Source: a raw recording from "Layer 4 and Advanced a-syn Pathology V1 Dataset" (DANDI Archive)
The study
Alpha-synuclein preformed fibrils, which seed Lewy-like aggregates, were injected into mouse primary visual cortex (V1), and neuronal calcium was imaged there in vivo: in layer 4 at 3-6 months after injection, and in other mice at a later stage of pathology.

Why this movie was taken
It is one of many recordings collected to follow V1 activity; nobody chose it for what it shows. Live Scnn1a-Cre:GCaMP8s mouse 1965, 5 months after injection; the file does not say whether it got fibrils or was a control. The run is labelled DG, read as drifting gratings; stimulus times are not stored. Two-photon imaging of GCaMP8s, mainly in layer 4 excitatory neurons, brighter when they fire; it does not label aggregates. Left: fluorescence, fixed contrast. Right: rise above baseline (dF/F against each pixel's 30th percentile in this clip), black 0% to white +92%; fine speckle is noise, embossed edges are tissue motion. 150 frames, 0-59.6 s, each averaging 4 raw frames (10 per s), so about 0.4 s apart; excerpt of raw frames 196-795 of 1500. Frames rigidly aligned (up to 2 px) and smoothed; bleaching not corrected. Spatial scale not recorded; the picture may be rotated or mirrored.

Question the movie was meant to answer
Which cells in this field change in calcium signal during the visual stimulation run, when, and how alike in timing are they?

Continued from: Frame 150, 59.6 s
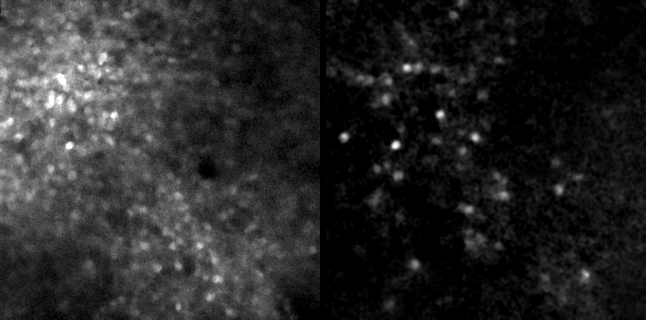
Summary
Layer 4 excitatory neurons relay thalamic visual input within V1, and GCaMP8s reports their recent spiking. Throughout this minute, small scattered subsets were active and replaced one another, while most cells did not stand out. Activity passed between subsets in the first 4 s. A group in and around the brightly expressing cluster rose within about a second at 12.4-13.2 s and tapered unevenly to about 18-22 s. A row of neighbouring somata in the cluster was active from about 23 to 30 s, and a separate trio was recruited in sequence by 32.4 s. After a trough at 34.0 s, widely separated cells rose together near 37.2 s. A long quiet spell followed at 40-44 s, with a weak recovery near 46-50 s and further troughs around 52-54 s. Broad staggered recruitment followed a field-wide lift at 54.8 s and was still turning over at 59.6 s.

Beneath these handovers the whole field, mostly neuropil, rose and fell with a period of 4.0 s. This carries about a fifth of its fluctuation once slow trends are removed; extra dips break the pattern. Five other recordings of the same run type, from this mouse and three others, were compared on the clock of the run. The rhythm is clear in four and weak in one, with closely matching phase. Chance movement or arousal would not align across mice, so the stimulus sequence is probably the pacemaker, directly or through behaviour it evokes. In layer 2/3 of mouse V1, neuropil responds reliably to gratings and its fluctuations are coherent over at least 200 micrometres (PMC5519560), which would fit.

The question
The movie answers this partly. Changing cells lie mainly in the expressing cluster, below it, between it and the vessel, and in the lower group, with a few across the vessel and in the upper corners. Onsets within a group usually fall within about one to two seconds (12.4-13.2, 31.2-32.4, 55-57 s), and the tightest within roughly one frame (37.2 s). Taken together, onsets cluster about three times more strongly than independent shuffling predicts, but they lock only weakly to the 4 s rhythm, as expected if each cell answers only some gratings. Durations differ more, from about a second to about twelve, and neighbours sometimes change in opposite directions (32.8, 50-51.6 s). Timing is therefore partly shared, not uniform. Without stimulus times, no response can be assigned to a particular grating, and without the animal's treatment, none to pathology.

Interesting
1. Two neighbouring somata below the cluster are both raised at 0.0 and 14.0 s, but only one clearly so at 38.0 s. They may share some input yet differ in tuning or inhibition. Confidence is moderate that these are real cell signals, low about mechanism. Tuning curves and repeated trials would test it, as would silencing local interneurons.

2. Several cells hold calcium for seconds, such as the touching pair at 12.8-18 s and one soma below the cluster from 38.4 to about 50 s. This outlasts the usual GCaMP8s decay (half-decay about 0.2 s in fly neurons, PMC10060165), suggesting sustained firing, although slow calcium handling is possible. Confidence is moderate. Targeted electrical recording with imaging would separate these, and known fibril and control animals could then be compared.

3. Some somata rise while the field signal is falling (37.2, 50.8-51.6 s), so local spiking can part from the surrounding signal. The field signal itself changes by similar fractions in most regions, with some uneven steps (14.4-15.2, 37.2-38.0 s), and does not follow the slight sideways shifts. Confidence is moderate to high for the somata, and moderate that the 4 s rhythm is a stimulus-paced response, because small focus shifts or changes locked to the sequence are not excluded. Stored stimulus times, a calcium-insensitive reference label, and running and pupil records would test this.

